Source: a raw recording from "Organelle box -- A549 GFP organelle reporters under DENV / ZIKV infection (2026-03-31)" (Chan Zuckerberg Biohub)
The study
Live A549 human lung adenocarcinoma cells, each well carrying one GFP-tagged organelle marker, are imaged every 6 h on a spinning-disk confocal, either uninfected (two replicate wells) or infected with Dengue or Zika virus.

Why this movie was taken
It is one uninfected control field (well B3) in a systematic collection; the EEA1 set has 17 uninfected, 9 Dengue and 9 Zika fields. It was not chosen for what it shows and may be uneventful. Left panel: GFP-tagged EEA1, a marker for early endosomes, as a maximum projection that may not span the whole cell depth (gamma 0.7, fixed contrast; brightest parts can saturate). Right panel: label-free phase of the same field, one plane. There are only 4 frames, at 0, 6, 12 and 18 h after the first; 0.352 µm per pixel. Cells can move, divide or detach unseen between frames. Bleaching, drift and focus are not corrected. No nuclear, membrane or infection channel is shown. Fields of one well may overlap and are not independent replicates.

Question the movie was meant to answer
Without virus, how do the EEA1 signal (distribution, brightness) and the cells' number, shape and arrangement compare across the four time points, as a reference for the infected wells?

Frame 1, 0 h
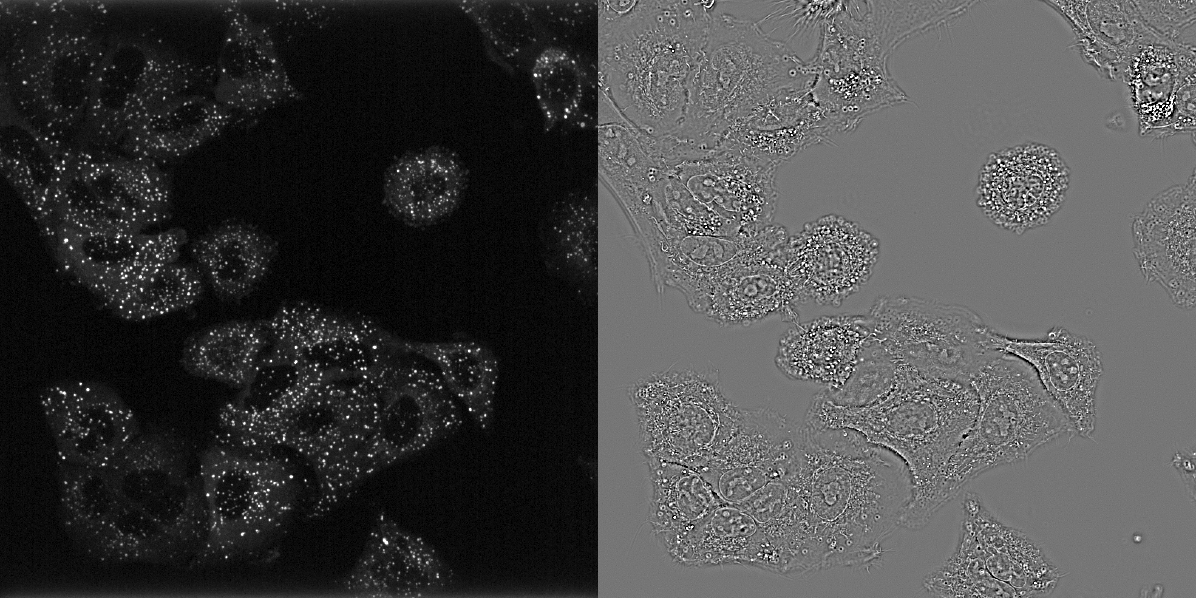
These A549 cells are running constitutive endocytosis, and GFP-EEA1 marks the compartment where incoming cargo is first sorted. In work on other cells, EEA1 docks on early endosomes by binding Rab5-GTP and the lipid PI3P, then tethers vesicles so they can fuse; cargo is recycled to the surface or passed on to Rab7-bearing late endosomes. Whether EEA1 leaves as each endosome matures, or stays on a lasting compartment that cargo passes through, is debated; work that included A549 cells favours the second [PMC7194439]. The faint haze is probably unbound cytosolic EEA1. Dengue and Zika enter by endocytosis, so this uninfected field sets the baseline for endosome pattern and cell growth.

At 0 h most cells hold many separate EEA1 puncta spread through the cytoplasm, with no single juxtanuclear cluster. Nuclei exclude the haze; spots over them, as in one lower cell, probably lie above or below in the projection. Neighbours differ in haze and in spot number and brightness, which could reflect reporter expression, endosome load or cell height.

The cells form spread epithelial islands with bare substrate between them, although a thin, dim lamella from the lower island already reaches the central one. A few compact, densely granular cells sit alone or at island edges; they still carry puncta, and one frame cannot say whether they are poorly spread, stressed or near division. At the top margin, a cell cut by the field edge is anchored by a fan of radial fibres, as in mitotic rounding, but no chromosomes can be judged.

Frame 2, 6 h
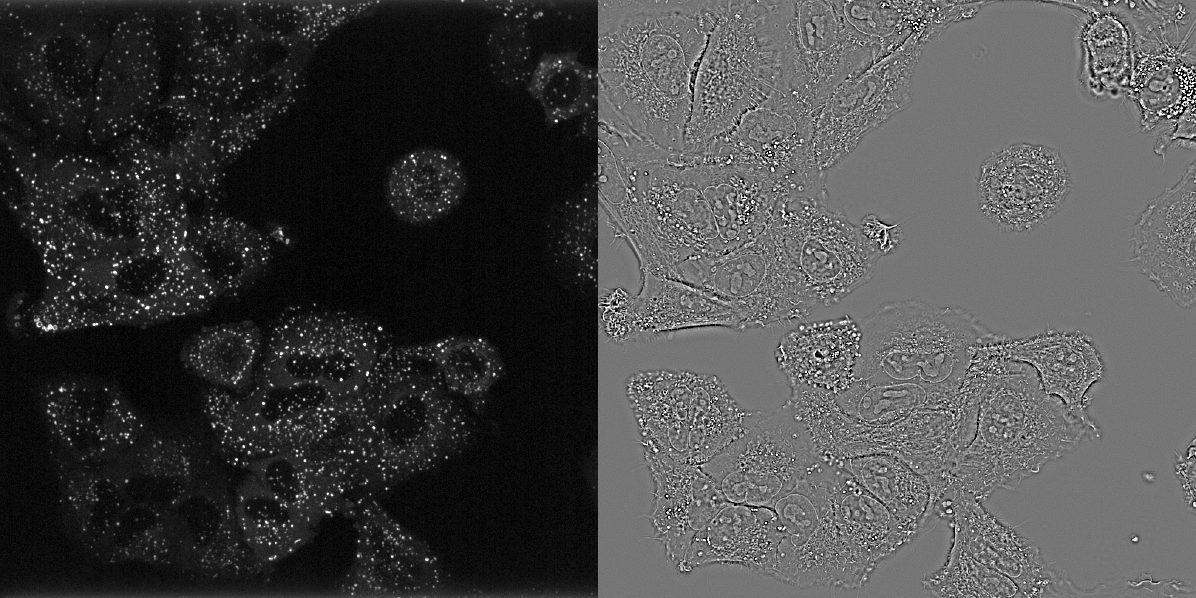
The epithelium is growing by both spreading and division while endosome identity is maintained: EEA1 puncta remain dispersed, and no general clustering or brightness shift stands out. At the upper right margin, a tall, elongated cell is probably in late anaphase: two transverse bands about 11 µm apart cross it in phase, one end blebs, and no nucleus excludes the haze. Its EEA1 puncta are still separate and scattered, so endosomes persist through this division. At the top margin, nuclei of spread cells now lie where the fibre-anchored cell was.

The compact granular cell beside the upper-left island has probably flattened into it, since a spread cell with a clear nucleus now occupies its place. For that cell, compactness looks like a reversible poorly spread state. The isolated cell is less granular but no wider. The compact cell touching the central island persists, with puncta partly ringing its nucleus.

In the lower island, two neighbouring nuclei with similar haze lie near where one bright cell sat, suggesting division and shared inheritance of reporter and endosomes, although migration could also explain it. The granular cell at that island's upper edge now holds two nuclei side by side where one large nucleus lay, again suggesting division. The lowest cell now contacts this island.

At one corner of the upper-left island, a spread cell holds a bright EEA1 patch with ring-like profiles, beside a ruffled body with dimmer rings. A ruffled tuft on the newly flattened cell is also EEA1-bright. These may be enlarged endosomes or macropinosomes at ruffling or retracting edges.

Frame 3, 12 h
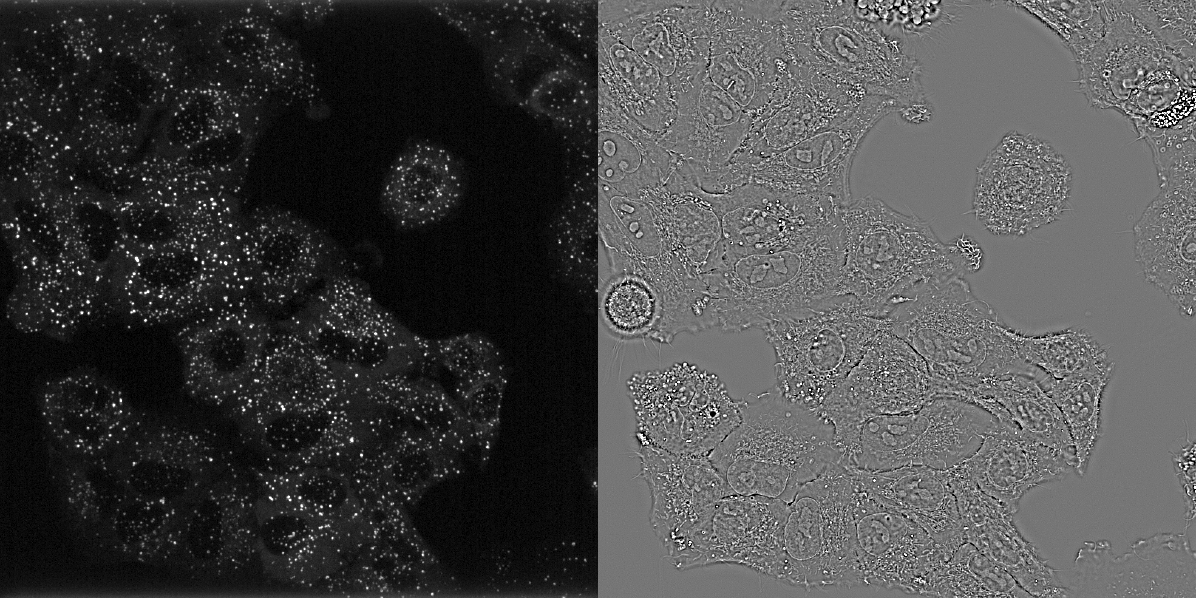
The epithelial sheet is closing its gaps while early endosomes keep their dispersed pattern. The upper-left and central islands now touch along a broad front, and the compact cell beside the central island has flattened into it with a clear nucleus and puncta throughout its cytoplasm. This strengthens the reading of compactness as reversible. The reverse also occurs: the cell with paired nuclei at the edge of the lower island has become thicker and more granular, its puncta pushed around two nuclear voids. The isolated cell has begun to spread without touching neighbours: its footprint has grown from about 800 to 990 µm², and it is flatter and less granular. At the upper right margin, spread cells occupy the place of the anaphase cell.

On the right edge of the central island, two adjoining cells occupy the place of one, probably after division. At the upper island's corner, a strongly rounded cell has fibre-like extensions and haze with no clear nuclear void, consistent with mitotic rounding, though no chromosome plate is visible and detachment remains possible. The bright EEA1 patch there has gone, so it was local and temporary. At the top margin, a rounded body packed with large vesicles, cut by the field edge, may be a dying or poorly attached cell.

A central cell with a lobed nucleus concentrates puncta toward its free edge, possibly reflecting positioning along microtubules. The bias was already present at 6 h and is now tighter. Neighbouring cells still differ in haze, with no clear overall brightness shift.

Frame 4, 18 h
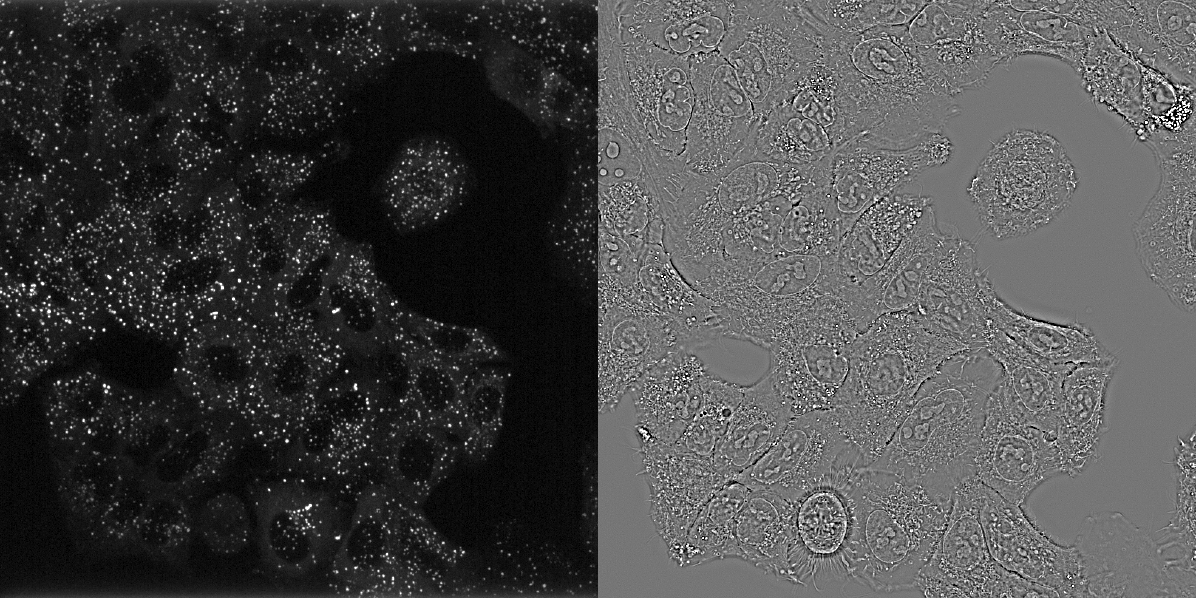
The cells have become a nearly continuous sheet through spreading and probably proliferation, while their early endosomes stay dispersed. They now bridge the upper gap and have narrowed the space between the upper and lower islands to a small hole. The thick, granular cell at the lower island's edge has given way to two flatter neighbours, as expected if its paired nuclei belonged to daughters that have separated and respread. The isolated cell keeps broadening, to about 1,100 µm², but still touches no neighbour.

The rounded cell from 12 h has gone and spread cells cover its place; division and respreading, or detachment, would both fit. In the lower island another cell has rounded up, held by radial retraction fibres. EEA1 haze fills it without a clear nuclear void, so mitosis after nuclear envelope breakdown is likely. Its bright puncta are few, but the cells in this part of the island were already dim and poor in bright puncta before it rounded, so this is probably a low-reporter cell rather than a mitotic loss of endosomal EEA1.

Beside the free edge of the central group, where puncta remain concentrated, two separate nuclei now lie in neighbouring cells. One may come from division or from a cell moving in; the frames do not show whether the lobed nucleus was their source. A few endosomes look larger or clustered, notably beside the rounded cell, but no sheet-wide redistribution or brightness shift is evident.

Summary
Uninfected A549 cells keep early endosomes as a dispersed population while building an epithelial sheet. In other cells, Rab5-GTP and PI3P recruit EEA1, which tethers incoming vesicles for fusion; cargo then moves on to Rab7-bearing late endosomes or back to the surface. The puncta therefore show a steady-state compartment; frames 6 h apart cannot follow individual endosomes or measure uptake.

At 0 h, the cells form islands with scattered puncta, the lower and central ones already linked by a thin lamella, alongside several compact granular cells. By 6 h, one compact cell has probably flattened into the upper-left island, a cell at the upper right margin is probably in late anaphase, and two places in the lower island hold a pair of nuclei where one lay. By 12 h, the upper-left and central islands have joined, another compact cell has flattened, and a cell at the upper island's corner has rounded. By 18 h, spreading and division have left a small hole between the islands, although a large gap remains around the slowly spreading isolated cell. A different cell is rounded on retraction fibres, probably in mitosis. Endosomes stay dispersed throughout.

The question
Largely answered for this field. All four frames show dispersed EEA1 puncta, with no sheet-wide clustering. Detected puncta stay at 64–66 per 1,000 µm² of cell area, and mean signal over cells varies by about 5% with no steady trend, so the EEA1 population grows in step with the sheet. About 6–7% of detected puncta saturate, and bleaching, focus and the limited projection are uncorrected, so small changes, or changes in the brightest endosomes, could be missed. Haze and spot brightness vary between neighbours. Cell cover rises from about 55% of the field to 62%, 71% and 77%, and visible nuclei from roughly 30 to the mid-40s by eye; cells become more tightly packed and connected. Division contributes, as the probable anaphase cell shows, but cells also enter from the edges and no division is seen from start to finish. Three other uninfected fields show a similar rise in cover with little change in puncta density. Local EEA1 clusters at 6 and 18 h, and rounded or dividing cells, show that such features can occur without virus. One field does not give their frequency.

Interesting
1. Endosomal EEA1 seems to persist through division. The probable anaphase cell at 6 h has scattered puncta, and in another uninfected field a cleaving pair and rounded cells also keep theirs. In other human cells, EEA1 endosomes remain in the mitotic cytoplasm but are sparse on the spindle [PMC6163544]. The few bright puncta in the 18 h rounded cell probably reflect a dim reporter, since that part of the island was dim beforehand. Confidence is moderate. Full-depth imaging every few minutes with a DNA dye and a second endosome marker would test this.

2. The isolated cell spreads late and slowly without contact: its footprint holds near 800 µm² to 6 h, then reaches about 990 and 1,100 µm² at 12 and 18 h as its granularity fades. Compact cells touching islands flattened within 6 to 12 h. Neighbour contact may speed spreading, or this cell may have attached late or be slow to recover from division. The slow spreading is clear; the cause is uncertain. Seeding single cells and pairs with viability and cell-cycle reporters would separate these explanations.

3. The cell beside the 18 h rounded cell has a bright EEA1 cluster near its nucleus. It may be enlarged or gathered endosomes. It is probably one of the bright-haze pair present since 6 h, so very recent division is an unlikely cause. Confidence is low. Frequent imaging with Rab5, Rab7 and microtubule markers plus labelled transferrin would distinguish fusion, clustering and delayed recycling.

